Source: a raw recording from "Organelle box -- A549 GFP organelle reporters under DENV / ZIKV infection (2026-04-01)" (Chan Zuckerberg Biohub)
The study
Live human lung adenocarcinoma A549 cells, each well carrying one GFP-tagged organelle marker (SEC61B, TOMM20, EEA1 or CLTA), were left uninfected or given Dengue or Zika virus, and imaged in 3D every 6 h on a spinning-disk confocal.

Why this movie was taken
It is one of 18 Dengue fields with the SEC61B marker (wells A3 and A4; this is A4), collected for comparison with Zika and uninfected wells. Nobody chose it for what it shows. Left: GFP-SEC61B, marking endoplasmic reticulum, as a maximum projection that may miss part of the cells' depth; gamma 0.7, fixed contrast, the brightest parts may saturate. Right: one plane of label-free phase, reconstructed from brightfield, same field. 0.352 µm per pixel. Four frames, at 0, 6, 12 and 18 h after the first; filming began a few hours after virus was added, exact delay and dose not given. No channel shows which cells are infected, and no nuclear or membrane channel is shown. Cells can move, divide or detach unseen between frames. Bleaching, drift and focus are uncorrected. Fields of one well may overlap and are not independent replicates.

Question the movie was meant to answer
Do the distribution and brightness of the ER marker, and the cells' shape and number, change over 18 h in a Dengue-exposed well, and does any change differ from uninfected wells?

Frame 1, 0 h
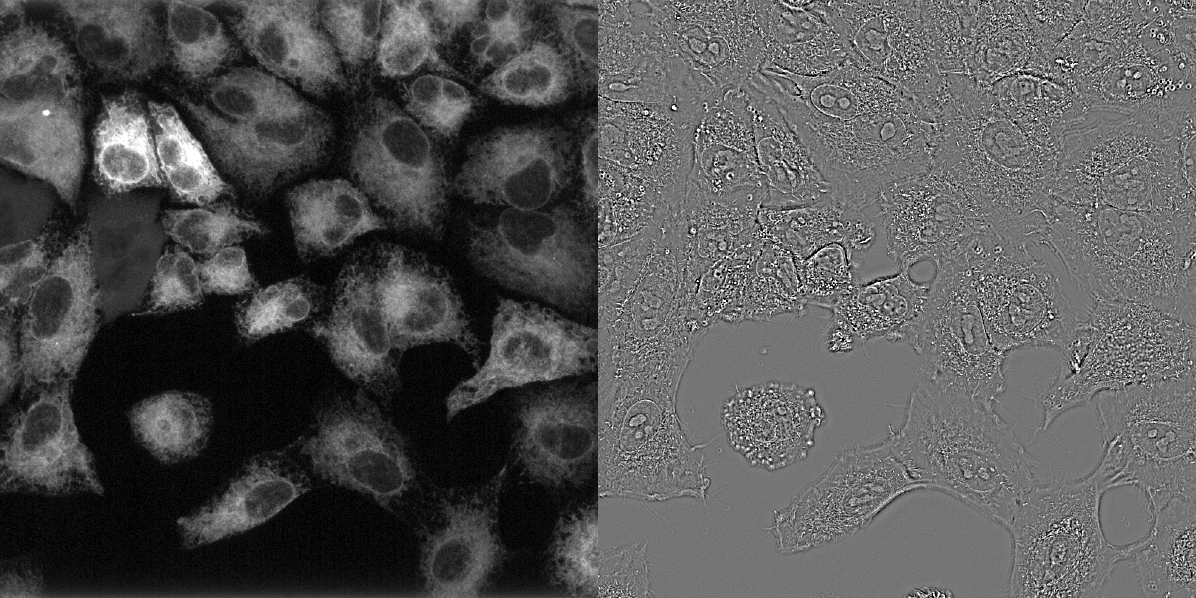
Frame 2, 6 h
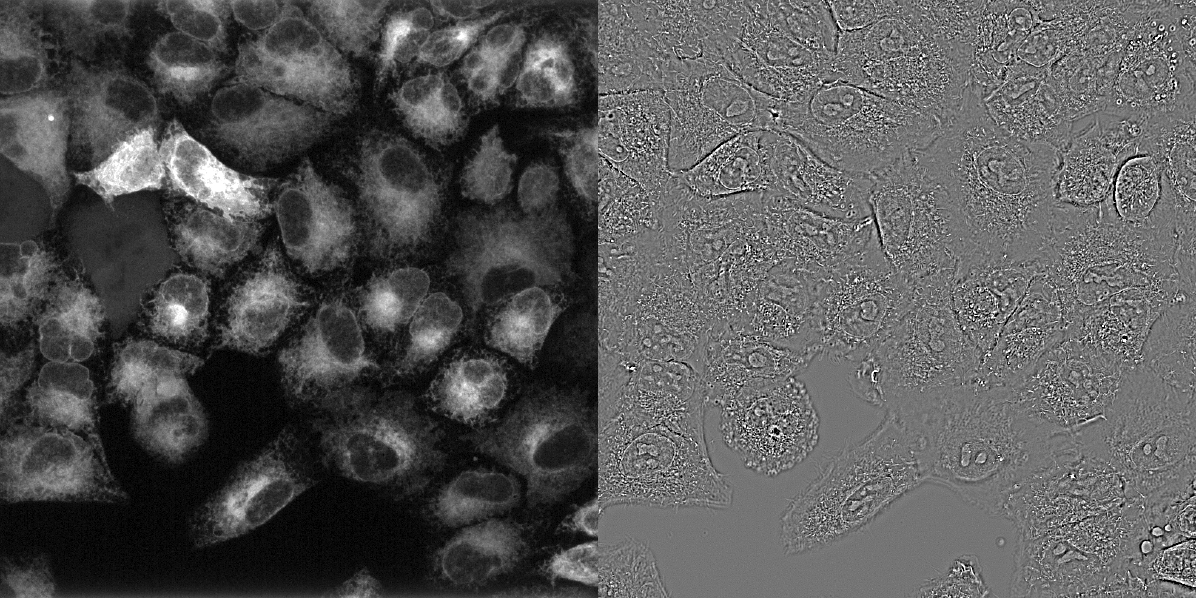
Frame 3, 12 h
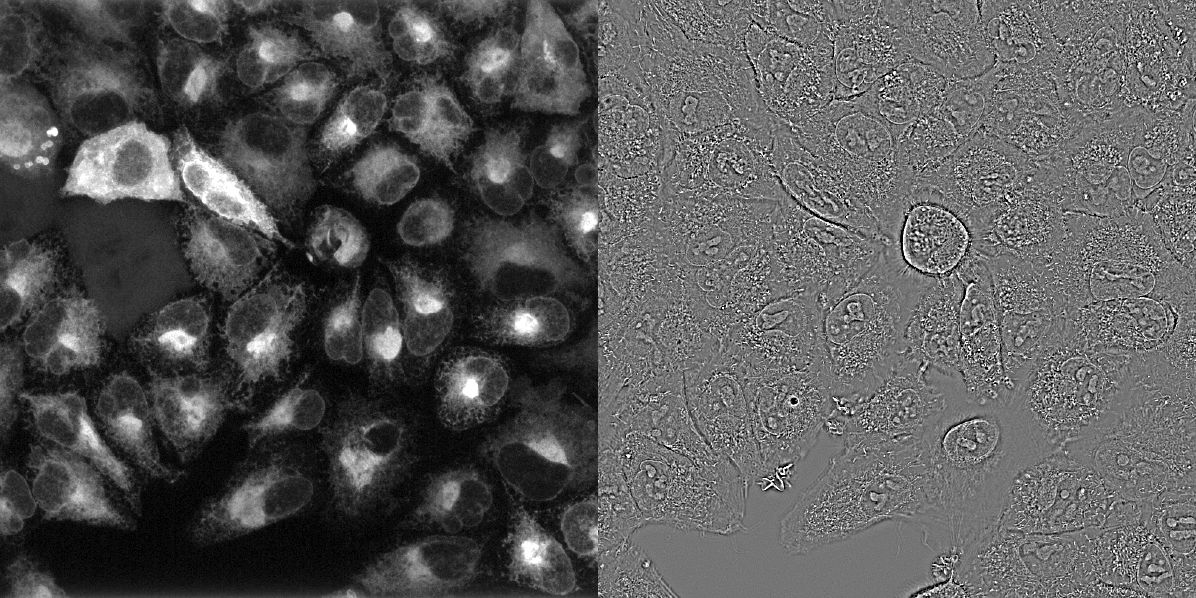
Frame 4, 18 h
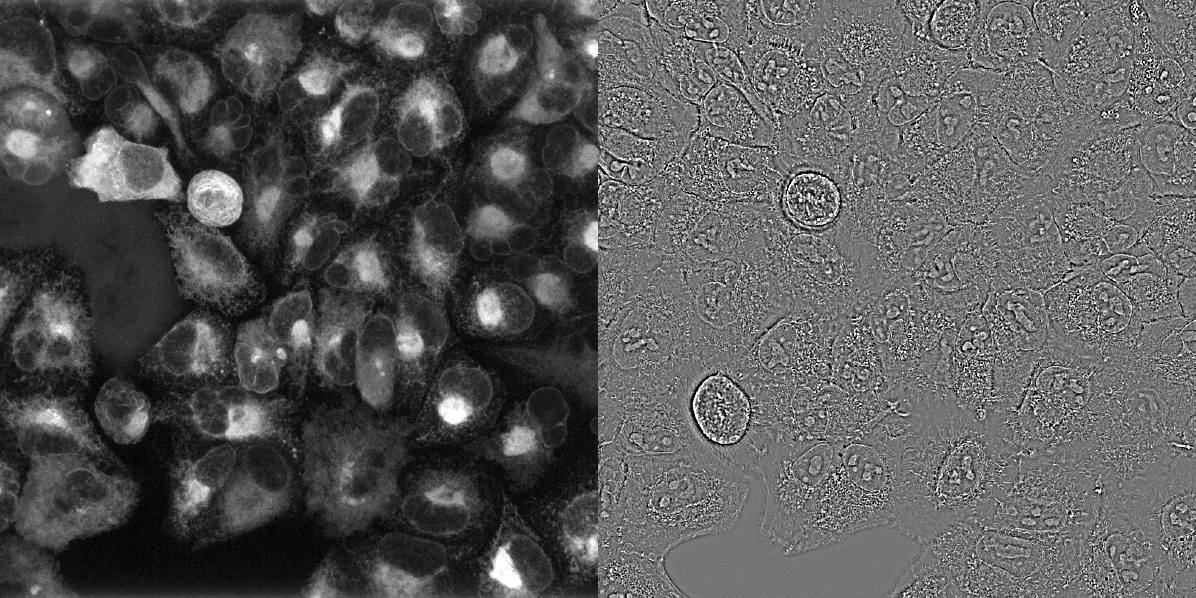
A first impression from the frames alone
ER mass sits in the notch or hub of deformed nuclei, as if gathered at one cell-centre site. Seen: most affected cells have one mass, usually in a nuclear indentation or between lobes, and at 18 h some petal-like nuclear outlines surround a bright centre. Known: in interphase the centrosome often lies in such a notch, and aggresome-like gathering is microtubule-dependent. Inference: Dengue-exposed cells may pull ER inward along microtubules and indent the nucleus. Alternatively, pre-existing lobed nuclei simply leave a pocket where ER collects. Lobed nuclei exist at 0 h and in uninfected cells, so lobing alone is not evidence.

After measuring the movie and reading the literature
Dengue ER lump forms at its usual side
In Dengue-exposed fields the endoplasmic reticulum condenses within hours into bright lumps beside the nucleus, often on its more concave side (23 of 33 nuclei measured), but the looser ER of uninfected cells lies there about as often (13 of 18), so the lump is new while its position is not.

Two tests bear directly on the first reader's mechanism. The one that could be run went against it: in 0 of 3 tracked cells did nuclear solidity fall steadily as the ER lump appeared (poor masks, two uncertain identities). The other, distance to the centrosome or dependence on microtubules, cannot be run here, and neither can infection be read cell by cell.

What is seen: at 0 h the ER marker is a net, somewhat denser on one side of the nucleus. By 12 h many cells carry a compact bright lump there. A strict local-contrast count rises 0, 12, 34, 36 in this field, and from 0 to 27 and 43 in two other Dengue fields, one from the second well; Zika ends at 8, two uninfected fields at 2 and 0. With a looser cut-off one uninfected field yields up to 25 objects, so the difference is compactness, not the existence of a perinuclear ER zone. Field A4_1 repeats a strip of this one and is not independent.

Position: I asked how much nucleus surrounds the ER peak, compared with other points equally far from the same nucleus. The peak ranks in the top tenth in 23 of 33 Dengue nuclei and in 13 of 18 uninfected ones; angle, rank and nuclear solidity do not differ significantly (p=0.13, 0.22, 0.19), only ER peak contrast does (p=0.002). So the lump forms on the side where ER already lies. It is strictly within the nuclear hull in only 7 of 33 Dengue nuclei and 0 of 18 uninfected, a weak hint: unblinded, hand-seeded, with lobes grouped by hand and several masks incomplete.

Projection matters. Bright ER over the nuclear rim would mimic a notch in a maximum projection, and my masks exclude bright pixels, which biases the same way. This could inflate notches and hubs; it does not explain lumps missing from controls under the same projection. Dengue fields were also denser than controls, with no density match, though the densest field, Zika, had few lumps.

In print, Zika gathers ER into a viroplasm beside a bean-shaped nucleus, with Dengue 2 making a similar body (PMC8699624); West Nile and Zika vesicles cluster at the MTOC in A549 cells; another study finds movement of Zika compartments independent of microtubules. The record reports no result. What is left as new is a live time course in Dengue-exposed A549 cells and the uninfected control for position. Viral cause, centrosome and force are inferred.

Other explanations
1. ER lies in the pocket that the nucleus already has (geometry only): about 0.65 for the position. For: 13/18 uninfected at rank >=0.9 vs 23/33 DENV; lobed nuclei at 0 h. Against as a full account: uninfected lobed nuclei lack a compact mass at the strict cut-off.
2. Virus pulls ER inward along microtubules and indents the nucleus: about 0.2. For: 7/33 vs 0/18 in hull; bean-shaped nuclei in ZIKV in print. Against: 0 of 3 tracked cells with steady change; solidity p=0.19; within DENV contrast vs solidity rho +0.26, p=0.14, the wrong sign; ZIKV compartment movement reported insensitive to nocodazole, while other work finds microtubules needed.
3. Crowding or culture age: about 0.15. Dengue fields are denser (foreground 0.76-0.88 vs 0.62 at 18 h). Against: the densest field, ZIKV (0.95), has 8 masses. No density-matched uninfected field was measured.
4. Projection or segmentation makes the notch: about 0.3 for part of the geometry. A bright mass lying over the nuclear rim in a maximum projection would look like an indentation, and my masks treat bright pixels as outside the nucleus, so they can carve a false notch, more so with brighter Dengue masses. It cannot readily explain the masses, which are absent under the same projection in controls.
5. Reporter aggregation unrelated to virus: about 0.07; the same reporter does not do it in the two uninfected fields.

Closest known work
Nearest: PMC8699624 (opened). ZIKV gathers most ER into one toroidal or spherical viroplasm beside the nucleus, typically distorted to a concave bean shape, centrosome closely associated; DENV-2 forms similar viroplasms (caption of Figure 1f,g suggests that it shows this). Same: one ER body in a nuclear concavity. Differs: fixed cells; DENV mature at 48 h there, here many masses by 12 h of filming (delay after virus unknown). Left as new: only a live time course in Dengue-exposed A549 cells, the uninfected control for position, and petal-like nuclei, not found in the passages read.
PMC13288479 (opened): WNV and ZIKV in A549 cluster replication vesicles and modified ER at the MTOC in a vimentin cage, HDAC6 and microtubule dependent; no DENV or nuclear-shape result in the passages returned.
PMC10754076 (opened): live ER clusters converge in perinuclear main compartments, movement independent of microtubules; no nuclear notch in the passages read.
PMC9640912 (opened): live DENV, perinuclear ER signal rises over about 20 h; nuclear shape not found.
PMC11647624 (opened): no virus; vimentin accumulates in nuclear concavities and promotes nuclear dysmorphia, including in TGFb-treated A549.

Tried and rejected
Unsmoothed tile correlation missed the overlap of A4_0 with A4_1; the smoothed version gave high values for unrelated fields too, so only the consistent offset with visible identity was accepted. Solidity at 0 h (0.92, 0.93) vs 18 h (0.89, 0.79): not used as evidence of change, because lobes were grouped differently and some masks failed. Contrast vs solidity within DENV: rho +0.26, p=0.14, against stronger masses going with more notching. Ring p99/median in tracked cell 1 was 11.5, 13.9, 12.9, 6.1, no rise, with empty background in the ring; so that cell's mass is by eye only. Cell 2 gave 2.3, 4.3, 7.4, 7.5, but its 0 h mask covers only part of the nucleus. The 2x cut-off did not separate A2_5 cleanly from Dengue.

